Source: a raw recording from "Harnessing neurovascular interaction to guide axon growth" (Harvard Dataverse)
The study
The authors grow microvessels from human brain endothelial cells (hCMEC/D3, unlabelled) and GFP-labelled human brain pericytes in collagen/hyaluronan hydrogels inside microfluidic devices, as part of work on spinal cord repair. No neurons or axons are described in this assay.

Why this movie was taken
It is one of several stage positions in a barrier assay. 4-kDa FITC-dextran is perfused through the gel, outside the vessels, here with 10 U/mL thrombin, used as a negative control intended to disrupt the barrier. High-hyaluronan gel, grown under flow, day 5, perfusion 1 µL/min (file name). One confocal plane; grey is 488 nm fluorescence, with GFP (bright cells) and dextran (diffuse) in the same channel; cells or lumens that exclude dye look dark. 59 frames, 60 s apart, 0 to 58 min; time 0 is the first frame and perfusion onset is unrecorded. 1.66 µm/pixel, field about 1.3 mm wide. Fixed contrast, gamma 0.7; the detector saturates in up to 33% of the field. Not registered; an abrupt view change at frame 8 is an imaging artefact (inferred sample or focus shift). Fields from this device may overlap, and not every field need contain a lumen.

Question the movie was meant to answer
With thrombin present, where and when does dextran fluorescence change in the gel, and does it change inside any vessel lumen in this plane?

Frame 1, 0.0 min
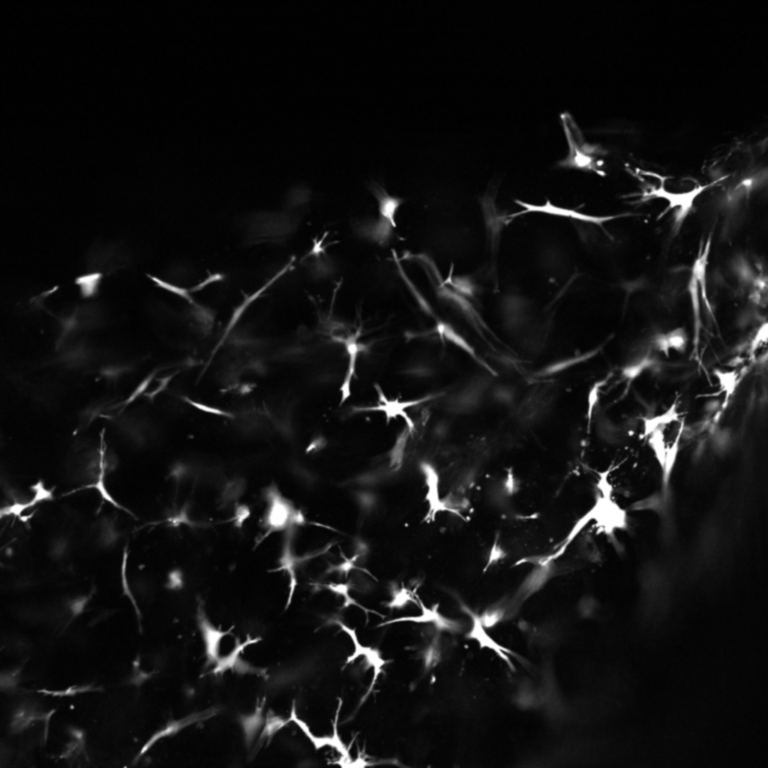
The gel holds two human brain cell types: unlabelled endothelial cells, which line the microvessels, and GFP-labelled pericytes, which in brain capillaries wrap the endothelium and support its junctions. Normally those junctions hold back even small tracers. Thrombin is known from other endothelia to activate PAR1 and RhoA, so that actomyosin contraction pulls cells apart and opens gaps between them. Here 4-kDa dextran comes from the gel side, so a leaky wall should let it pass inward and brighten a lumen, while a tight wall should leave the lumen darker than the gel around it.

At time 0 little or no dextran is detectable. The gel between cells is nearly black, so almost all signal is pericyte GFP. The pericytes are well spread, either elongated or star-shaped with several branched processes, which indicates adhesion to the matrix; blurred ones lie above or below the plane. Small bright specks near some cells may be shed fragments.

Pericytes are sparse or absent in two regions, above the cell band and beyond its lower-right margin, where some align along the boundary. These could be gel borders, channels or a large lumen. Without dye in the gel, no lumen can be identified by exclusion, and barrier state cannot yet be judged.

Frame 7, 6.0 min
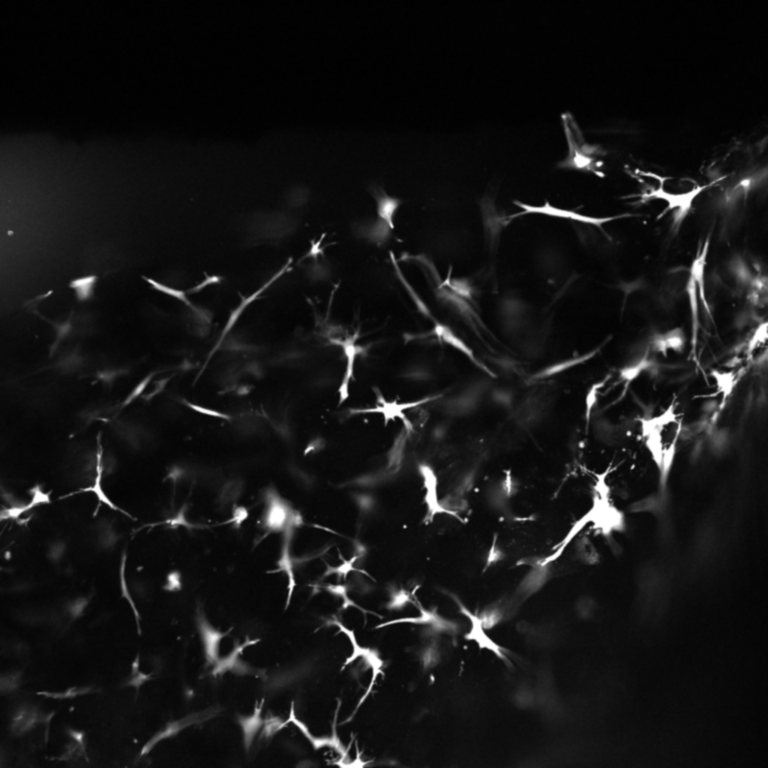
Dextran is now reaching the field, but it has hardly entered the gel among the cells. A very faint haze appears at 2 min in both pericyte-poor regions, the strip above the cell band and the space beyond its lower-right margin, so both probably draw on the same supply. The lower-right haze then stays nearly level, while the strip brightens again between 5 and 6 min, strongest at its far left end and fading along its length. Tracer is probably arriving in the strip from that side.

The haze stops at a straight upper edge, probably an impermeable device wall. On the other side it fades near the first pericytes. This makes the strip more likely a supply channel or cell-free gel margin than a vessel lumen, though the plane alone cannot prove it. The gel may slow dye entry, or the dye may simply not have had time to diffuse in.

The pericytes keep their branched shapes. They creep by up to about 5 µm, slightly farther on the left, which suggests a small sample shift or gel settling. Thrombin, if it travels with the dye, has probably barely reached them. The dark spaces among them still cannot be read as tight lumens.

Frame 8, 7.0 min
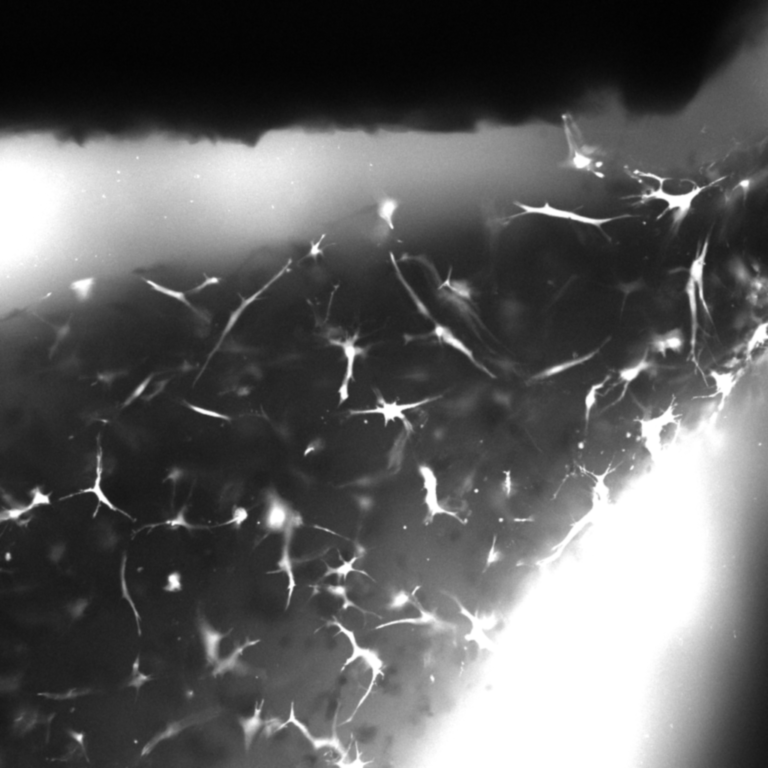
Dextran has now arrived in force, flooding the pericyte-poor regions on both sides of the cell band within a minute. A 4-kDa tracer would diffuse only about 100-150 µm in that time, so bulk flow must have filled the broad lower-right region. That region is therefore probably a supply channel or other open fluid space rather than a lumen filled by leakage from the gel. Its dye stops steeply along the aligned pericytes, which seem to mark the gel face.

The gel between the cells also brightens, most near this margin. Some dye has probably entered there, but light from dye outside the plane could contribute, especially deeper in the band. Small dark spots in the lower-middle gel may be unlabelled cells excluding dye; none is clearly a lumen.

The upper dye edge is jagged and steps upward at the right, so my "straight" device wall is less certain. Pericytes that remain visible keep their shapes, with no evident contraction to thrombin; those at the margin are partly hidden by saturation.

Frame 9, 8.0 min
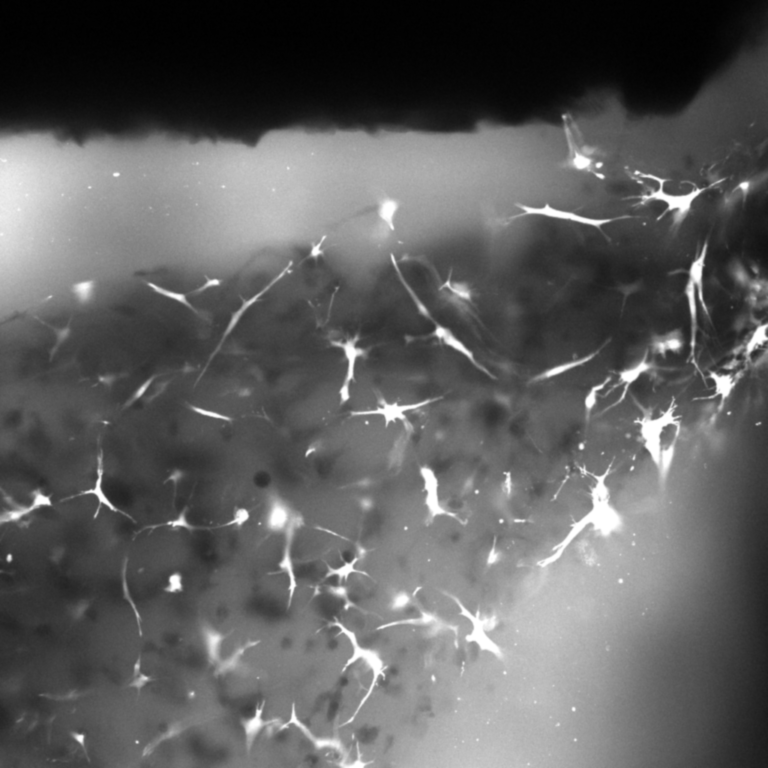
Dextran has now spread through much of the gel between the cells, which brightens even far from either margin while the lower-right space drops out of saturation. A concentrated front mixing or washing onward, with some dye moving into the gel, would explain this. Pericytes hold their places to within about 3 µm and stay in focus, so a shifted view does not explain the change. Out-of-plane glow from the space still blurs how much dye has entered, so this cannot be taken as an entry rate.

With dye around them, many dark bodies now stand out in the left and lower gel. Most are probably unlabelled endothelial cells, single or clustered, excluding dextran. One sharp, round body about 30 µm across could be a cluster or a lumen in cross-section. It is dark now, but without a visible wall it does not demonstrate a tight barrier.

The margin pericytes reappear spread and branched, with no clear contraction. The steep dye edge I used to place the gel face was exaggerated by saturation; brightness now grades across it.

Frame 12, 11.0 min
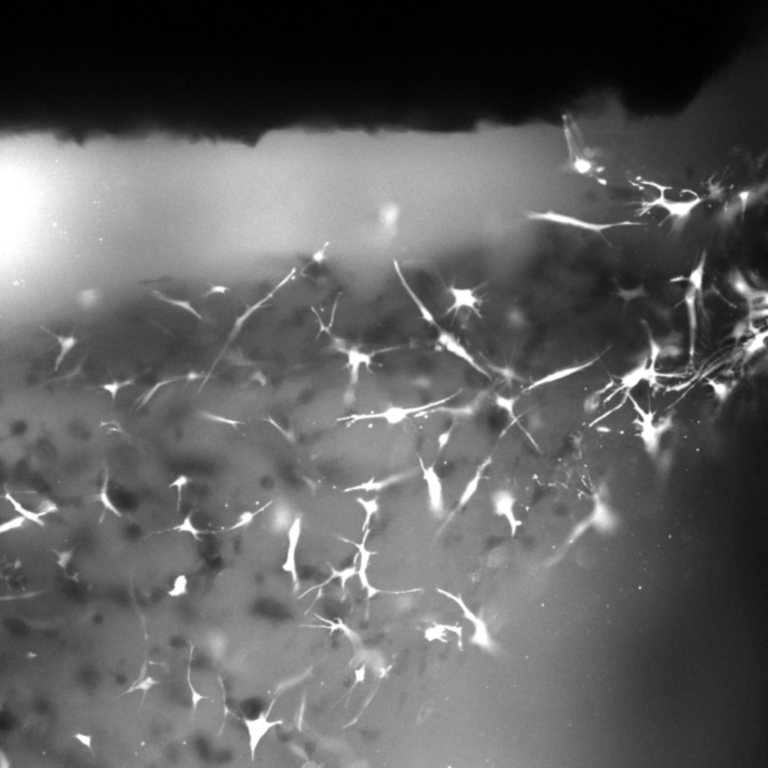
Dextran supply is now uneven: the tracer keeps building up at the far left of the upper strip, which saturates, while the lower-right space steadily dims until its outer part is darker than the gel. Fresh dye still seems to arrive from the left, and dilution or washout probably explains much of the dimming. Bright specks in that space change position every minute, supporting moving fluid there.

The interior gel goes on gaining dye, most clearly far from the lower-right margin, so tracer is still spreading inward. The zone bordering the upper strip stays darker than deeper gel, so that face is probably not its main route of entry.

The gel itself begins to move: cells on the left and at the right margin shift about 11 µm in 3 min while the upper dye edge stays in place. Pericytes fade or sharpen at different places as they are carried through the plane, which is not growth or retraction; none clearly contracts. The round dark body I suggested might be a lumen nearly vanishes with this movement, making a compact cell or cluster more likely. Its fading is not evidence of leakage, and no lumen is identifiable yet.

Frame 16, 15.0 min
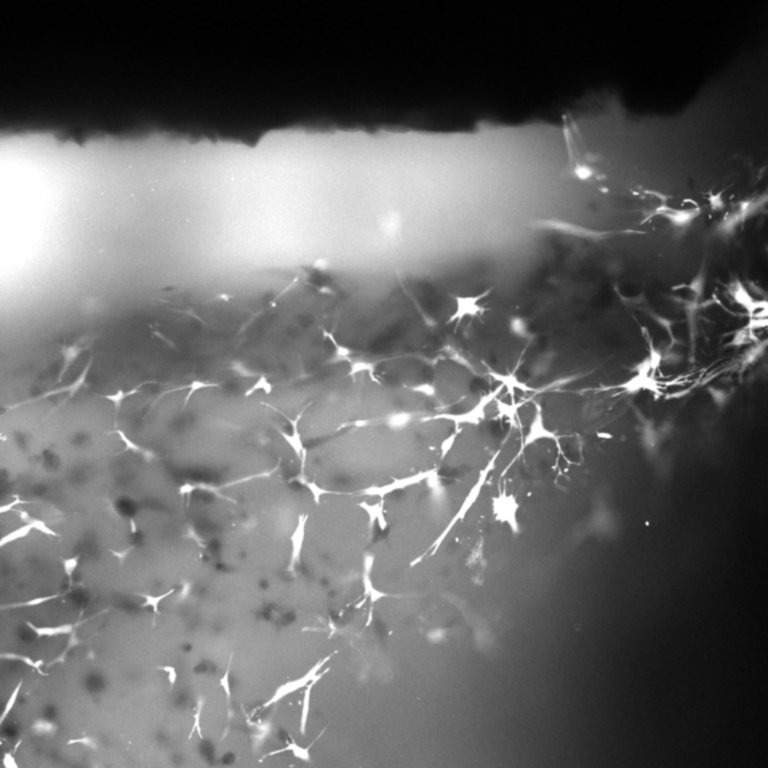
Dextran now changes in opposite directions on the two sides of the cell band. The upper strip keeps filling, with a second bright stretch building mid-strip beyond a dimmer one, while the lower-right space keeps losing signal and its dark zone advances toward the gel. Interior gel still gains tracer, so near that margin it is now brighter than the space outside. If this is washout, dye there could diffuse back out, though the changing depth of the margin may contribute.

The gel keeps moving: cells on the left shift another 15 µm or so and those at the right margin about 13 µm, past a stationary upper dye edge. Margin pericytes blur as others sharpen. Beside the lower-right margin, beaded branches seen earlier turn out to belong to a cell body that comes into view from 12 min. Whole processes appearing within minutes are far too fast for growth, so the tissue is probably passing through the plane, and I see no clear thrombin contraction. A nearby granular body may be a degenerating cell.

An elongated dark patch beside a pericyte process in the left-central gel could be an endothelial cord, but shows no resolved wall. No lumen is identifiable, so leakage remains untested.

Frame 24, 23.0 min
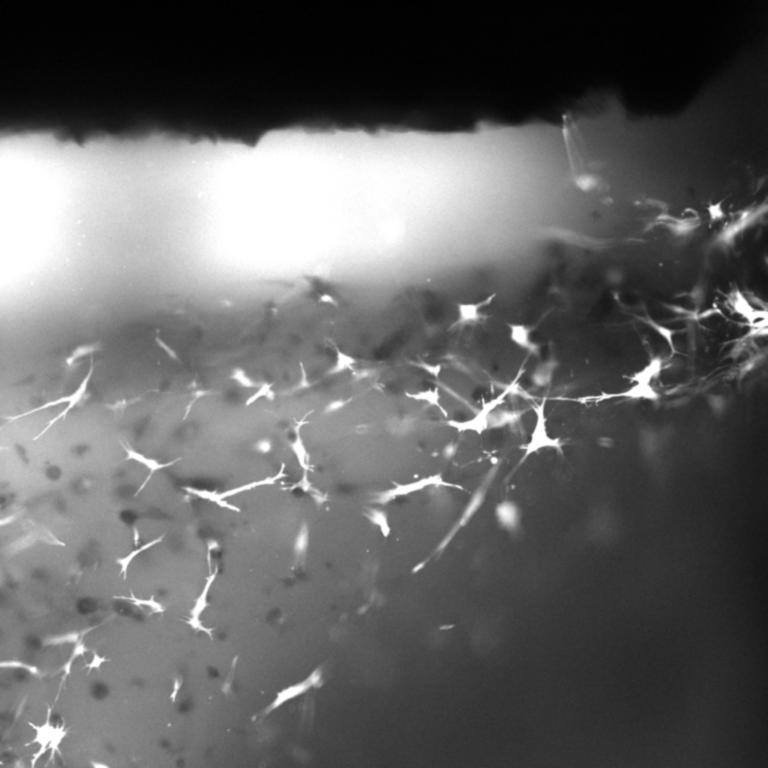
Dextran keeps accumulating in the upper strip, where the middle stretch saturates from about 18 min and a dimmer stretch separates it from the left end; depth or supply may vary along the strip. The bordering gel stays darker than deeper gel, although 8 min is enough for free 4-kDa dextran to diffuse several hundred micrometres. Exchange there is probably restricted, perhaps by packed cells, unless the gel is simply thinner there.

The lower-right space passes its minimum: its outer part is dimmest near 16 min and the side near the gel at about 17-20 min, and both then recover slowly, consistent with mixing or renewed supply. Gel toward that margin dims while far-left gel holds its signal, which fits dye loss toward the space, although changing depth may contribute.

The gel moves about 14 µm more but has nearly stopped by 23 min. A spiny margin pericyte seems to round up, resembling contraction, but its neighbours blur too while spread pericytes sharpen elsewhere, so a change in depth is likelier. The elongated dark patch in the left-central gel persists, still without a resolved wall or lumen; leakage remains untested.

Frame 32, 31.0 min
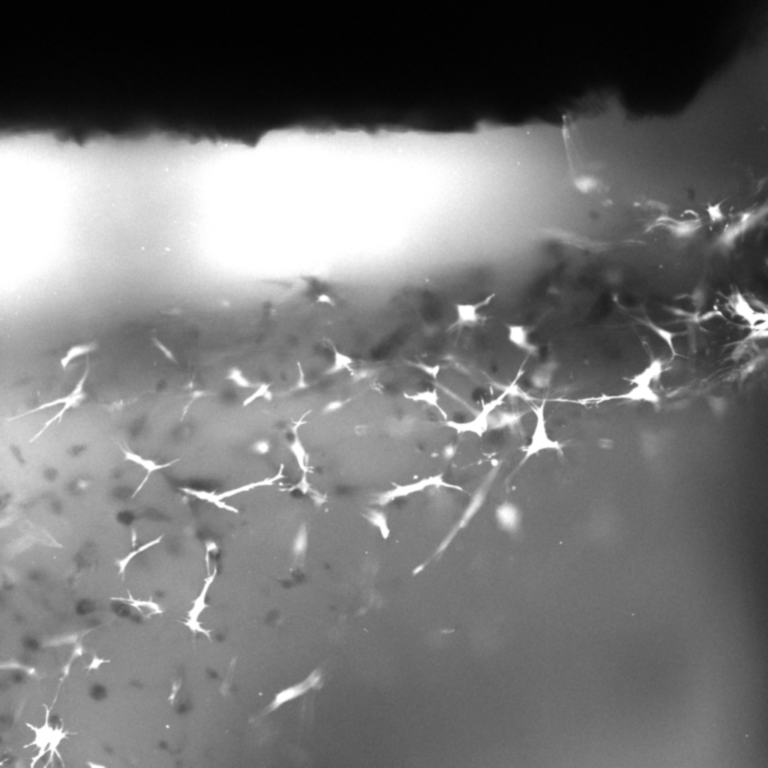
Dextran is returning to the lower-right space, so the earlier dimming was not a lasting washout. The slow recovery continues as a steady, broad brightening throughout this interval, while the far edge of the space stays dark. Nearby pericytes keep the same focus and the gel moves only about 3 µm, so a change in depth is a weak explanation this time. The gel beside the space brightens rather than dims in exchange, and a brighter haze appears in the space's outer corner, away from the gel. The tracer is therefore probably resupplied through the space itself, perhaps by uneven perfusion, rather than diffusing back from the gel.

The upper strip also gains dye, its mid-strip saturated patch widening mostly rightward, yet the bordering gel stays comparatively dark, still consistent with restricted exchange.

Margin and interior pericytes keep their spread processes more than 20 min after dye flooded the field. In cultured endothelium thrombin contracts cells within minutes; these pericytes show no such response. Unlabelled dark bodies and the elongated left-central patch still exclude dye, but none shows a lumen wall, so leakage remains untested.

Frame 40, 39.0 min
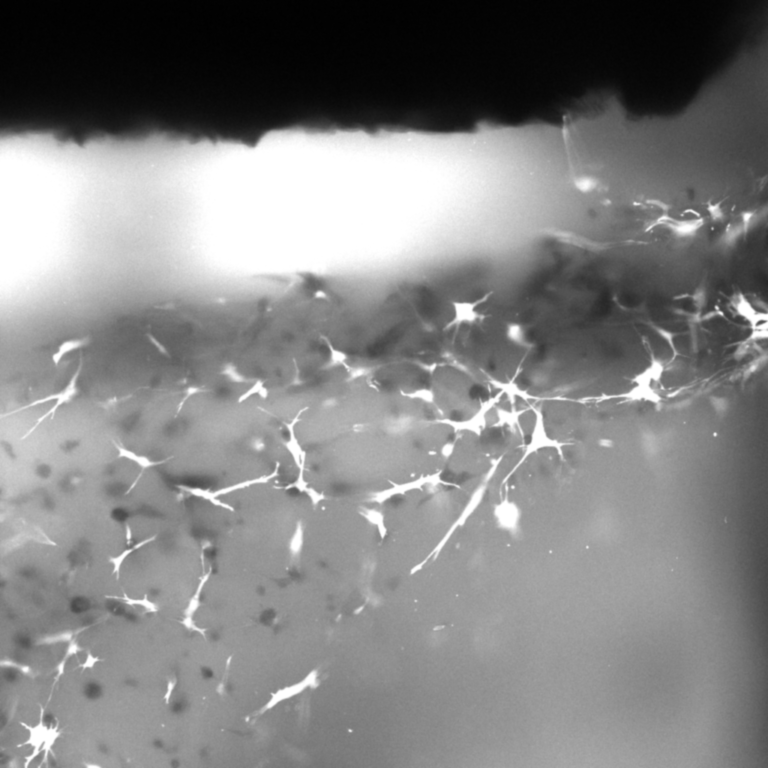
Dextran keeps refilling the lower-right space, which by 39 min about matches the interior gel, so the gradient across the gel face has largely flattened. Gel near that margin brightens too, while far-left gel ends little changed, which still fits resupply through the space rather than loss from the gel. At 32 min gel and upper strip brighten together within a minute, and the gel then partly slips back. This was probably a small supply pulse, though a brief change in illumination is possible. Different bright specks appear in the space in each frame, supporting moving fluid. Against the raised dye, dark patches beside margin pericytes become clearer, probably unlabelled cells.

The gel now moves back the way it came. Pericytes toward the left shift 8-9 µm and those mid-band about 6 µm, while those at the right margin and the upper dye edge hardly move. Unequal movement means the gel is deforming, perhaps as fluid pressure relaxes.

The long margin pericyte sharpens and the round body beside it shows a thin stalk, while another cell blurs, so this is depth rather than growth. No pericyte clearly contracts. The gel beside the upper strip stays darker, and the left-central patch remains dark without a resolved wall, so leakage into a lumen is still untested.

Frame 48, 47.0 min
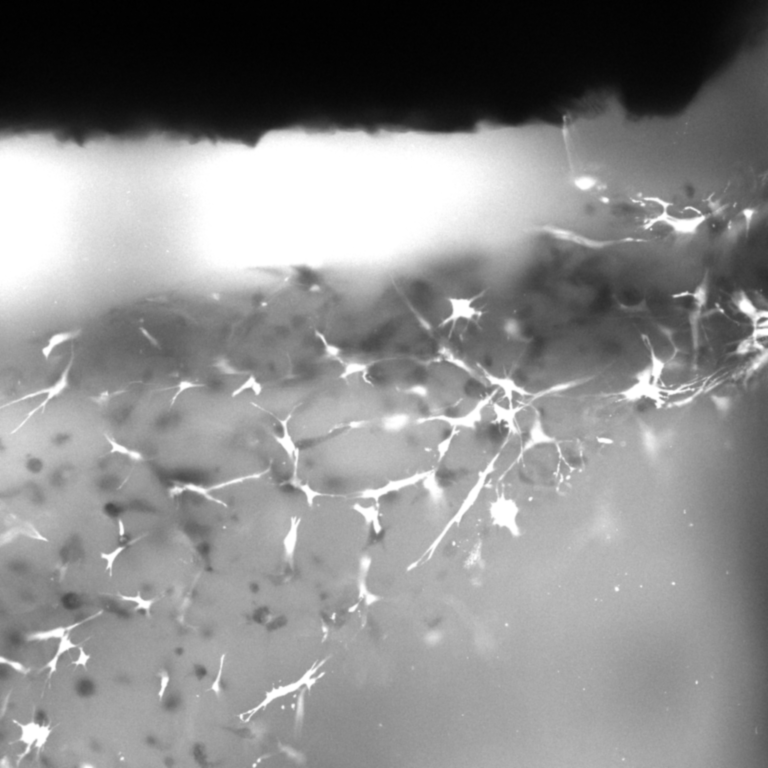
The gel is still moving back and carrying its cells through the imaging plane. Pericytes on the left shift another 13 µm or so, those mid-band about 10 µm, those at the right margin about 4 µm, and the upper dye edge not at all. The cells now in focus are largely those last seen sharp at about 15-16 min, so the changing view mainly reflects gel movement in depth, perhaps driven by fluid pressure.

At the lower-right margin, a triangular pericyte dims as beaded branches and a granular body sharpen beside it. Both were seen earlier, so this is probably a return to a previous depth, not thrombin-induced retraction or fresh beading.

The branches partly surround a rounded, dark-outlined structure that clears by 46-47 min. Its interior is nearly as bright as the gel, so it could be unlabelled cells around a dye-containing space. Without a continuous wall or an observed dark-to-bright change, it shows no leakage.

Dextran rises slightly in the lower-right space; gel bordering the upper strip stays darker, and the left-central patch still excludes dye.

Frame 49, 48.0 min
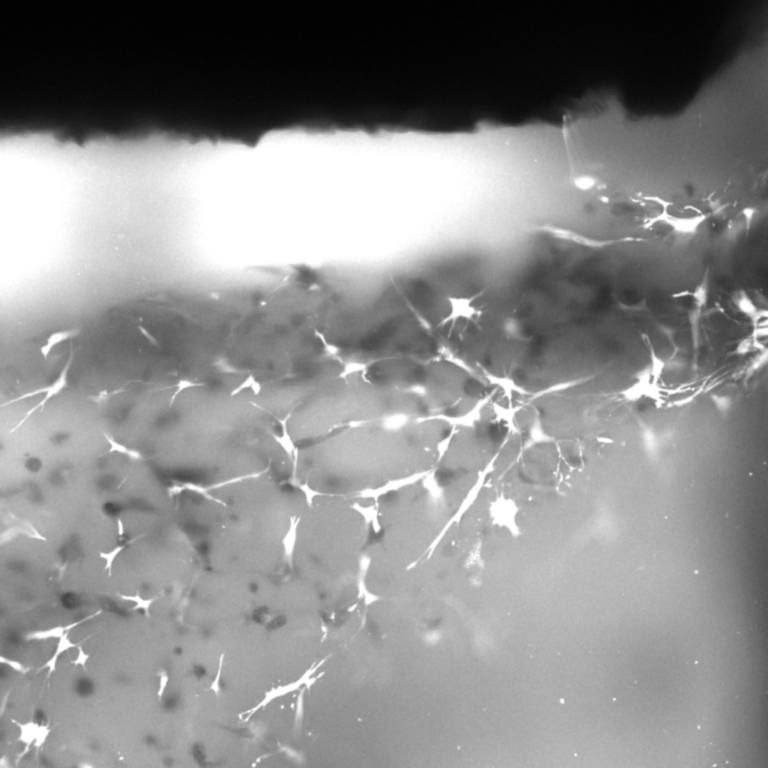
Little changed in this minute: dextran holds nearly level in the gel, the upper strip and the lower-right space, so supply and loss are probably close to balanced over this step. Bright specks in the lower-right space again sit in entirely new places while the margin pericytes beside it stay put, so fluid there is still moving even though its average dye level is steady.

The triangular margin pericyte dims and softens further, while the rounded structure below it, roughly 60-70 µm across, gains a clearer dark rim. This continues the slow change in depth, since the pericyte's outline and branches stay in place rather than drawing in. The rim is probably unlabelled cells excluding dye, but it remains incomplete, and the interior stays close to gel brightness without rising. It could be a dye-filled lumen or simply gel encircled by cells, so it cannot report thrombin-induced leakage.

Pericytes at the left shift only a few micrometres more, with no contraction.

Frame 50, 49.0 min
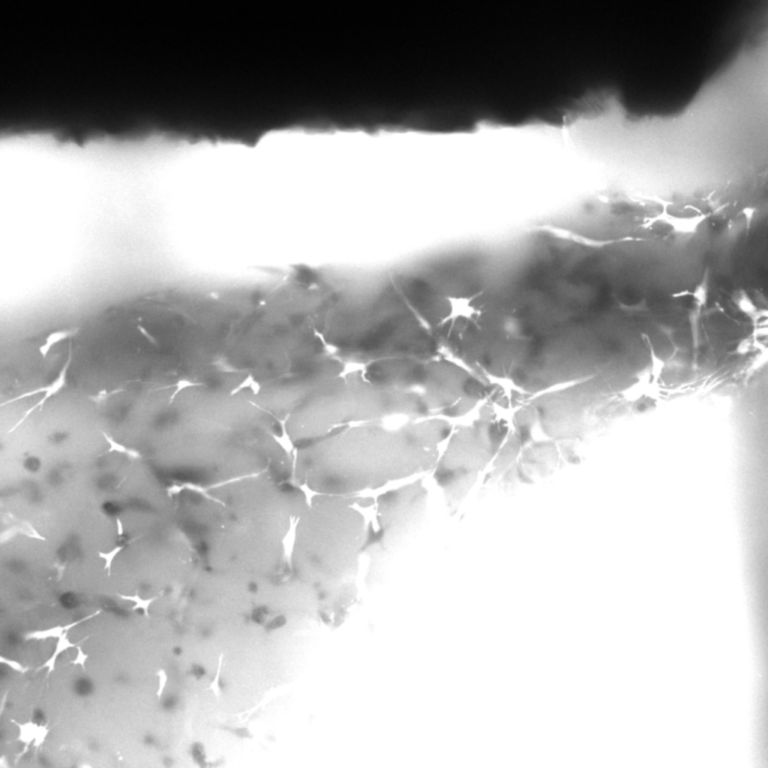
Dextran has flooded the lower-right space again, from a nearly steady level to saturation within one minute. As at 7 min, filling several hundred micrometres this quickly needs bulk flow, probably a fresh pulse through the supply channel, so the balance I suggested at 48 min was only momentary. The upper strip brightens and saturates farther right in the same minute, which hints at a shared change in supply. The distant left gel changes little and its pericytes keep their positions and focus, arguing against a brightness or view artefact.

The adjoining gel brightens too, most near the margin, probably from dye entry plus out-of-plane glow. The star-shaped pericyte and granular body there are masked by saturation, not necessarily lost; those still visible do not contract.

The rounded structure's interior brightens with its surroundings while its incomplete rim stays darker. Glow and open gaps could both explain this, so it does not demonstrate thrombin-induced leakage into a lumen.

